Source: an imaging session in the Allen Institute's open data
# When the picture stops changing, inhibition in visual cortex changes hands

A mouse runs in front of a screen of stripes and waits for them to turn. For ten or twenty seconds nothing happens on the screen, but the inhibitory neurons of its primary visual cortex do not hold steady. One group, which answered the last change strongly, winds down. A second group, concentrated near the cortical surface, climbs to more than twice its earlier level, and drops back when the stripes finally turn.

The climb looks like anticipation of reward. However, this mouse gave up the task halfway through the hour, and the climb carried on. It may instead be a drift towards the state these cells occupy when no stripes are shown. Even so, the inhibitory population keeps track of which stripes are there.

## The circuit and the experiment

Cortical inhibition comes from several families of cells. Parvalbumin cells inhibit the cell bodies of excitatory neurons, and somatostatin cells inhibit their dendrites. VIP cells, named for vasoactive intestinal peptide and commonest in the upper layers, mainly inhibit other inhibitory cells. Layer 1 has further types of its own. Other work shows that VIP and somatostatin cells inhibit each other and favour opposite conditions: VIP cells prefer faint patterns and are suppressed by strong ones, which drive somatostatin cells (Millman et al., 2020, eLife).

In this four-month-old male mouse, inhibitory neurons of all families carried the calcium indicator jGCaMP8s, so the families were seen together but could not be told apart. The recording followed 517 cells in eight planes, each 400 µm wide, from 44 to 321 µm deep. Activity is given as ΔF/F, the percentage by which a cell's fluorescence exceeds its baseline. Differences are in percentage points.

The session belongs to the first stage of training on a change-detection task. A stationary grating stays on the screen and occasionally turns by 90°, and a prompt lick earns water. Licking early postpones the change. Later stages flash their images, but here the circuit faced one uninterrupted picture for anything from 7 to 72 seconds (median 9). There were 286 changes. For 30 minutes the mouse worked eagerly, answering 106 of 109 scored changes and licking at 4 of 15 sham changes, when the grating stayed put, although early licks cut short 72% of its trials. It then quit, perhaps sated, and answered only 10 of the next 159 changes.

## An unchanging grating moves two groups in opposite directions

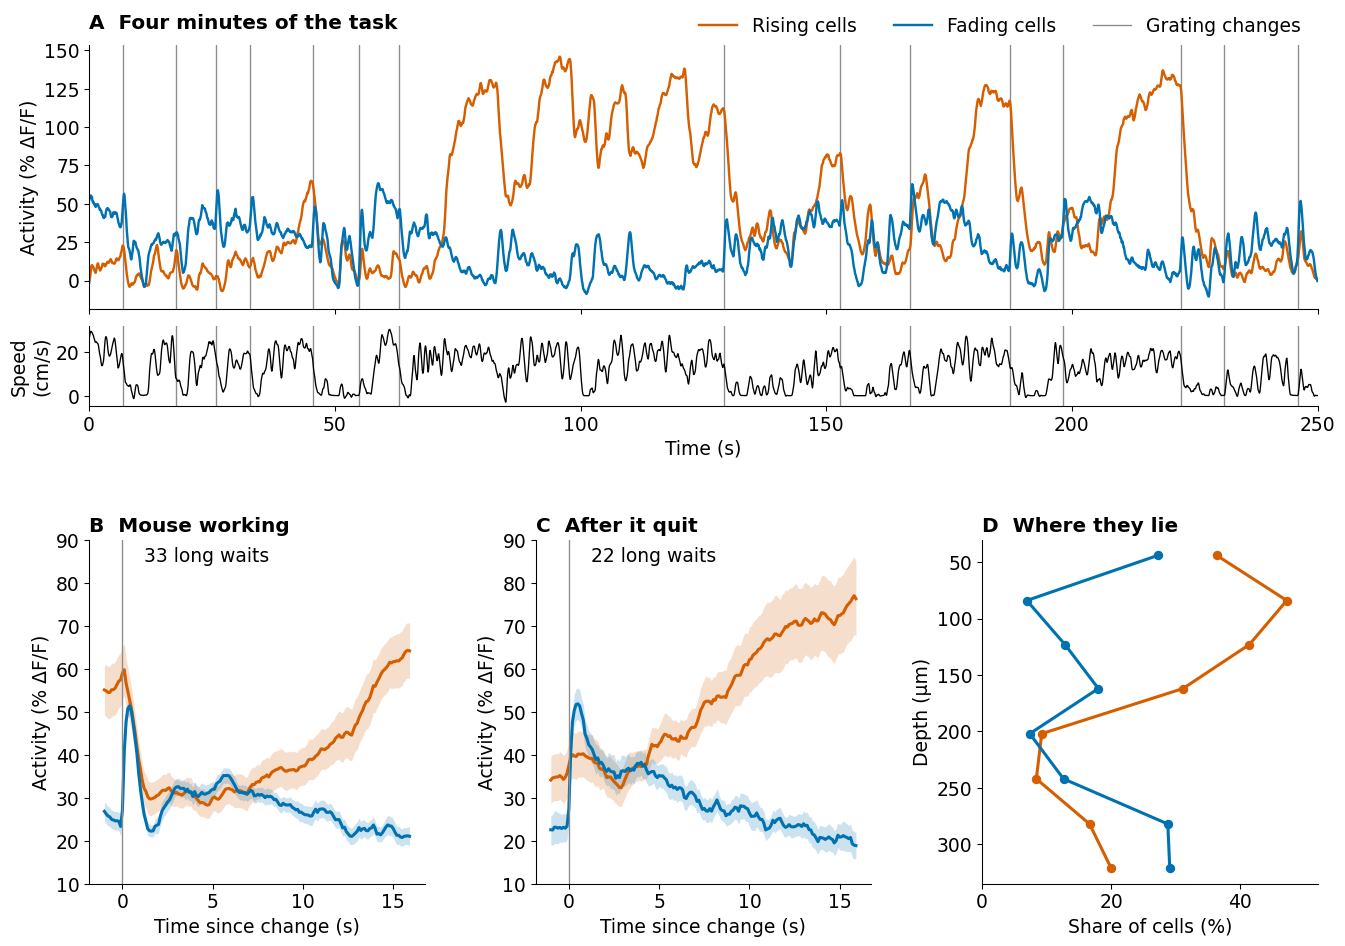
Most cells were sensitive to the age of the grating, meaning the time since it appeared. With running, licking and slow drift allowed for, 64% became more active as it aged and 17% became less active. The 133 cells (26% of all) that gained more than half a standard deviation of their own activity are called rising cells here. The 88 that declined, mostly by less than that, are called fading cells. They are the two ends of a continuum.

A few seconds after a change the groups stood level, at 31% and 30% ΔF/F. By 11 to 14 seconds the rising cells had reached 55% and the fading cells had dropped to 24%. Beyond 20 seconds they stood at 76% and 16%. The exchange was unequal, and the whole population rose from 31% to 43%. Over the hour, running speed averaged about 15 cm/s at all three ages. Each cell kept its tendency, with a correlation of 0.81 between the two halves of the session. Both trends belonged to the cell bodies: over a stretch in which the surrounding tissue gained 1%, raw fluorescence grew by 10% in rising cells and fell by 3% in fading cells.

The smooth averages (panels B and C; shading is the standard error) hide irregular single events. In the clear example in panel A, the rising cells stay low for a while and then surge. They passed 70% ΔF/F in 44 of the 55 waits that lasted at least 16 seconds. The median crossing came at 10 seconds, but the middle half of crossings spread from 8 to 16 seconds, so the group would make a poor clock.

While the mouse moved, the two groups also opposed each other from moment to moment. Their correlation was −0.56, and stayed near −0.5 beyond what grating age and behaviour explained. This opposition is clear only once the shared glow of the surrounding tissue is subtracted, so its strength is uncertain.

One plausible mechanism is adaptation acting on a pair of rivals. As the visual drive to one group weakens, the group it was holding down would escape and push it lower still. There is a precedent: during a sustained high-contrast drifting grating, most VIP and parvalbumin cells grow more active while 68% of somatostatin cells decline (Heintz et al., 2022, Nature Communications). That the rising cells are largely VIP cells, and the fading cells largely somatostatin cells, is a reasonable guess that this recording cannot confirm.

## The rise does not need the prospect of reward

In later stages of this task, VIP cells ramp up between familiar images, and further when an expected image is left out (Garrett et al., 2020, eLife). The slow rise here could likewise reflect expectation, or simply the licking that produces most long waits. The mouse's quitting tests both ideas, although it still licked sporadically and received 13 free drops of water.

Cells identified as rising from the working half alone still climbed after the mouse had quit, from 42% to 76% ΔF/F between about 4 and 12 seconds. The rise came no later than before. It was half complete at about 9 seconds, against 12 seconds during work. Ten long waits contained neither a lick nor a reward. In these the same cells climbed from 42% to 90% while the mouse slowed slightly, and the fading cells fell in all ten.

Nor did the rise make the mouse readier to act. Reaction times were 0.40 seconds after shorter waits and 0.41 seconds after waits longer than 14 seconds. Premature licks were, if anything, rarer when the rising cells were most active, at 0.30 bouts per second against 0.44 when they were least active. An expectation of the next picture that is indifferent to reward remains possible.

An early rise does seem to need an active animal. In a motionless mouse the rising cells stayed near 10% ΔF/F for the first 11 seconds of a grating. In a fast-running mouse they went from 45% to 74% over the same span. In the few still periods later in a wait they averaged about 40%, so stillness may only delay the rise. During stillness the two groups also stopped opposing each other and fluctuated together (correlation +0.39). Arousal probably supplies the excitation, and the age of the picture decides which group benefits. Pupil size was not available, so a contribution from arousal that running does not reveal cannot be excluded.

## Depth matters more than sideways distance

Rising cells made up 40% of the inhibitory cells between 44 and 162 µm, peaking at 47% at 84 µm, but only 13% of those below (panel D above). Fading cells were commonest at the extremes. They formed 27% of the top plane and 29% of the two deepest planes, against 12% in between. The fading cells in the top plane, which should lie in layer 1, are a caution against the simple naming above, because somatostatin cell bodies are scarce there.

Within a depth, the groups were intermingled, and neighbours were no more alike in their sensitivity to grating age than chance predicts. Shared activity also depended little on sideways distance. Pairs in adjacent planes correlated at 0.30 when 20 to 75 µm apart sideways and at 0.27 when more than 250 µm apart. Correlation fell further with depth, from 0.31 within a plane to 0.17 across about 200 µm or more. Only about half of that fall reflects separation, because cells in the top plane and the two deepest correlated weakly even within their own plane (about 0.2).

Group membership outweighed both. Two rising cells correlated at about 0.5 even on opposite sides of the field, whereas a rising cell and a nearby fading cell correlated at −0.03. Fading cells were a looser group, at 0.2. The rising cells thus behave as a single sheet at least 400 µm across. A widespread common input, with different cell types stacked at different depths, would produce this arrangement.

## A change resets the balance, and an old grating resembles no grating

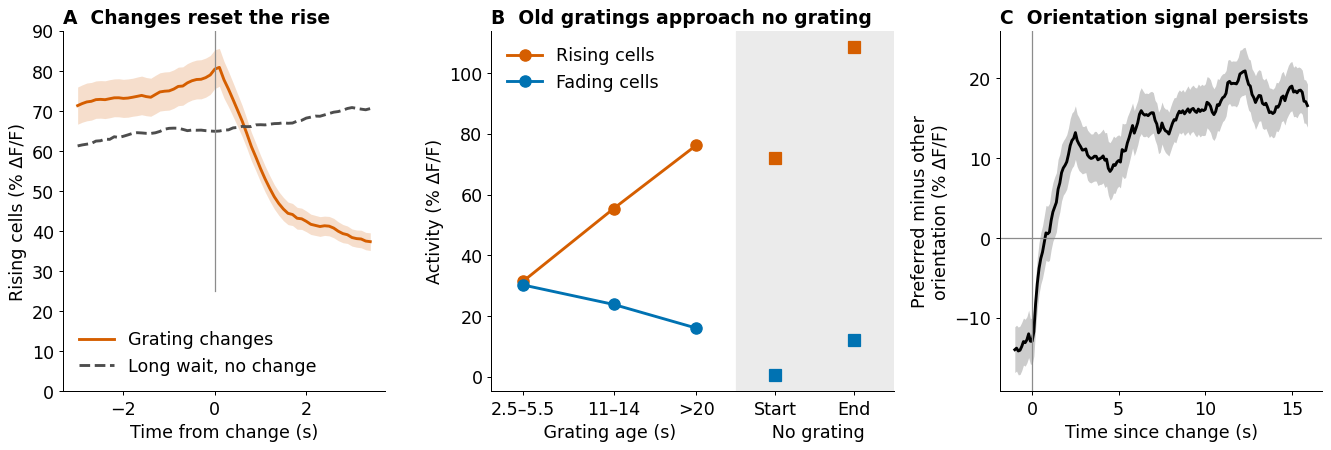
A change excited 72% of all cells and suppressed 16%, with the population response starting within a tenth of a second. Sham changes did nothing. Of the 88 fading cells, 86 were excited, and the group jumped by 24 points in the first half second. The rising cells gained only 2 points on average: nearly half were excited and a third suppressed.

After waits longer than 14 seconds, a change brought the rising cells down from 77% to 41% ΔF/F within three seconds (panel A). At comparable moments without a change they edged upwards. The fall needed neither water nor a lasting stop. It followed all 14 unanswered changes that met a moving mouse after a long wait, although running speed had usually recovered by then. Premature licks, which also slowed the mouse, did not cause it. The rising cells did collapse 28 times with no change on the screen, typically as the mouse slowed. An eye movement that refreshed the retinal image could do this, but that is a guess.

The length of one wait therefore shapes the response to the next change. In a moving mouse, the rising cells' first reaction was a gain of 5 points after waits under 9 seconds and a loss of 3 after long waits. The fading cells made about the same jump either way, but started lower after a long wait and reached only 45% instead of 55%.

About 20 seconds without a grating at each end of the session hint at where the drift is heading (panel B). Before the first grating, with the mouse running at its usual pace, the fading cells were at baseline (1%) and the rising cells stood at 72%. After the last grating the values were 12% and 108%. A brief sprint followed that grating's disappearance, so arousal may have contributed, but the rising cells still averaged about 90% once the mouse stood still. Across all cells, the effect of grating age correlated with the effect of having no grating at 0.55 and 0.59 for the two periods. These samples are brief, but they agree. They suggest that a fresh grating suppresses the rising cells, and that the climb is their release from that suppression.

## The identity of the grating does not fade

The obvious conclusion would be that the cortex gradually stops registering a stationary pattern. The cells contradict it. Several seconds after a change, 71% of them distinguished the two orientations. Their preferences were moderate, typically 36% ΔF/F for the better orientation and 22% for the other, and were stable between the halves of the session (correlation 0.84).

This signal did not shrink with time (panel C; it starts negative because the previous grating had the other orientation). In long waits the gap between preferred and other orientation was about 10 points at 3 to 6 seconds and 17 points at 13 to 16 seconds. Fifteen seconds after the change, the population pattern identified the orientation in all 55 long waits, each judged from other trials. Even the fading cells kept their orientation difference while their overall activity sank. The age of the picture and its content are carried side by side, so a simple loss of all visual input cannot explain the drift.

The preferences were lopsided. Of 368 selective cells, 295 (80%) favoured the same orientation, horizontal by the usual convention. Only the deepest plane was evenly split, 23 cells to 22. Inhibitory cells are thought to pool many excitatory neighbours, which would cancel individual preferences and expose any bias the neighbourhood shares.

Part of that bias may concern where the bars fell. Each orientation came in two versions, a half turn apart, which should only shift the bars. One horizontal version raised population activity 9 points above the vertical gratings, the other only 3. The population told the versions apart on 93% of trials for one orientation and 100% for the other. Six seconds into the next grating it still revealed which version had come before, on 70% and 85% of trials, where chance is 50%. This was not lingering indicator signal from the earlier pattern, which had vanished by about three seconds. Local adaptation to the old bright and dark bars, something like an afterimage, is a plausible source, though a lasting shift of gaze could contribute.

## The response to change survives quitting, and a lull follows reward

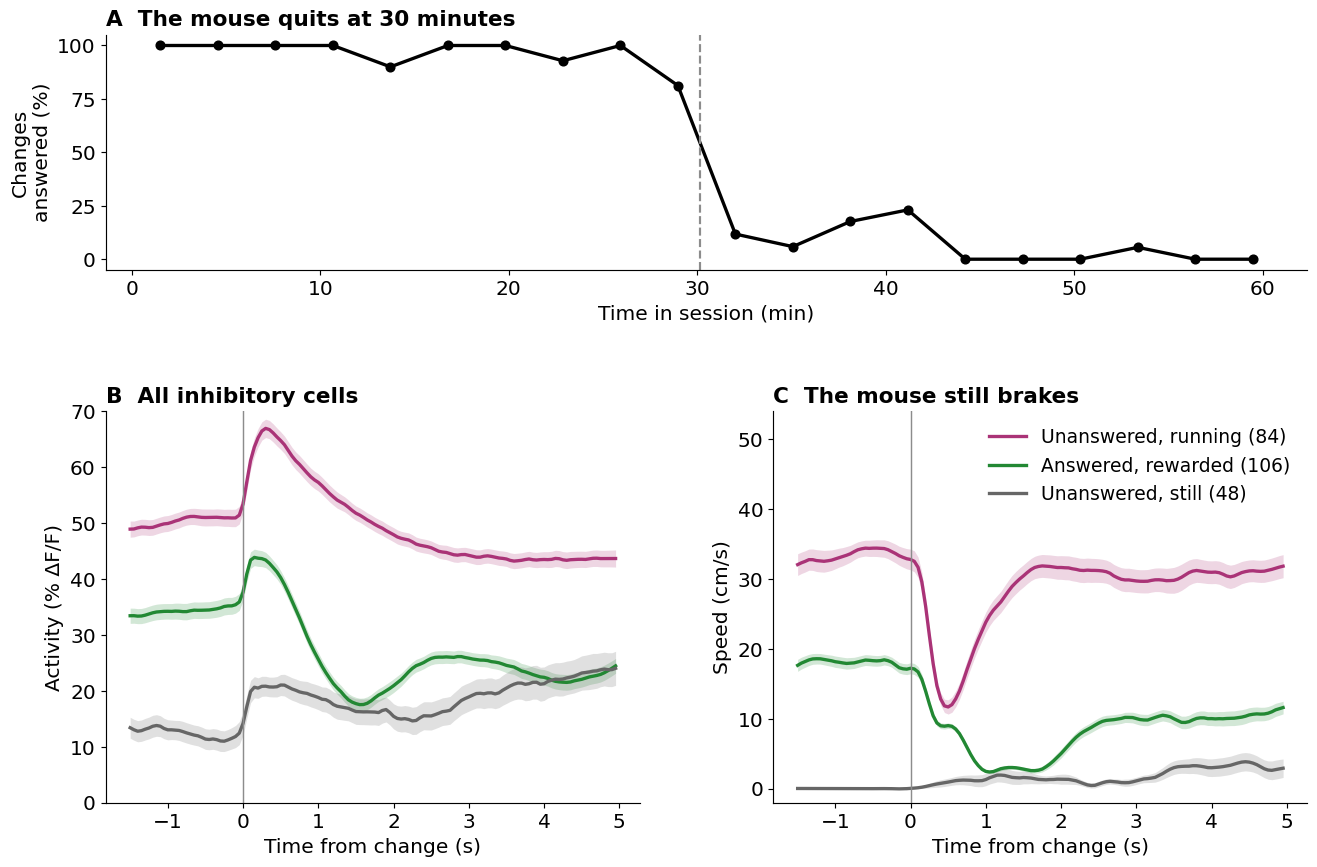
When the mouse stopped answering (panel A), its inhibitory cells did not stop responding (panel B). In the first quarter second, before the usual lick, the population gained 9 points on answered changes. It gained 13 points on unanswered changes during running and 9 on unanswered changes during stillness. What differed greatly was the level from which the response started. In the second half, 79% of cells were more active during running and 9% less, and the population averaged 46% ΔF/F against 11% at rest. This matches reports that running recruits all three major inhibitory families during visual stimulation (Pakan et al., 2016, eLife).

The mouse itself was evidently still detecting the changes. On 84 unanswered changes during running it braked from 34 to 14 cm/s within about half a second, then ran on (panel C). It slowed by at least a quarter on 90% of them, and did not slow on average at sham changes. These misses therefore probably reflect lost motivation, with the cause lying beyond this patch of cortex.

Rewarded changes were followed by a broad lull. One to two seconds after the change, as the mouse drank, population activity had fallen from 35% to 20% ΔF/F. Three quarters of the cells were reliably below their earlier level and only 11% above it. The rising cells fell by 22 points. This is notable because reward activates most VIP cells across the cortex in mice learning an auditory task (Szadai et al., 2022, eLife). Here the mouse stopped to drink, and similar stops without reward in the working half produced about half the lull (8 points against 15). Lost running drive and the visual reset could well hide a reward signal, so the lull does not show that reward itself suppresses these cells.

## Cells that seem to ignore the change are not blind

Sixty-three cells (12%) had no reliable average response in the first half second after a change. Averaging hid most of their responses: about two thirds of such cells reacted promptly to at least one of the four gratings, and about a quarter were excited by one grating and suppressed by another. Of the 63, 54 also tracked the age of the grating and 43 distinguished the orientations. Hardly any cell was indifferent to change, age and orientation alike, although many effects were small and truly silent cells may never have been detected.

## What this suggests

This one session shows that a steady picture does not produce steady inhibition. Over 10 to 20 seconds, inhibitory activity in a moving mouse grows overall and shifts from cells that signal a fresh pattern to a mostly superficial group that is also active without a pattern, whether or not the animal is working for water. If the guessed identities are right, the shift would gradually lift inhibition from the dendrites of excitatory neurons while the scene stays constant, perhaps raising their sensitivity to whatever comes next. Excitatory cells were not recorded, and the mouse reacted no faster after long waits, so that function remains a conjecture.

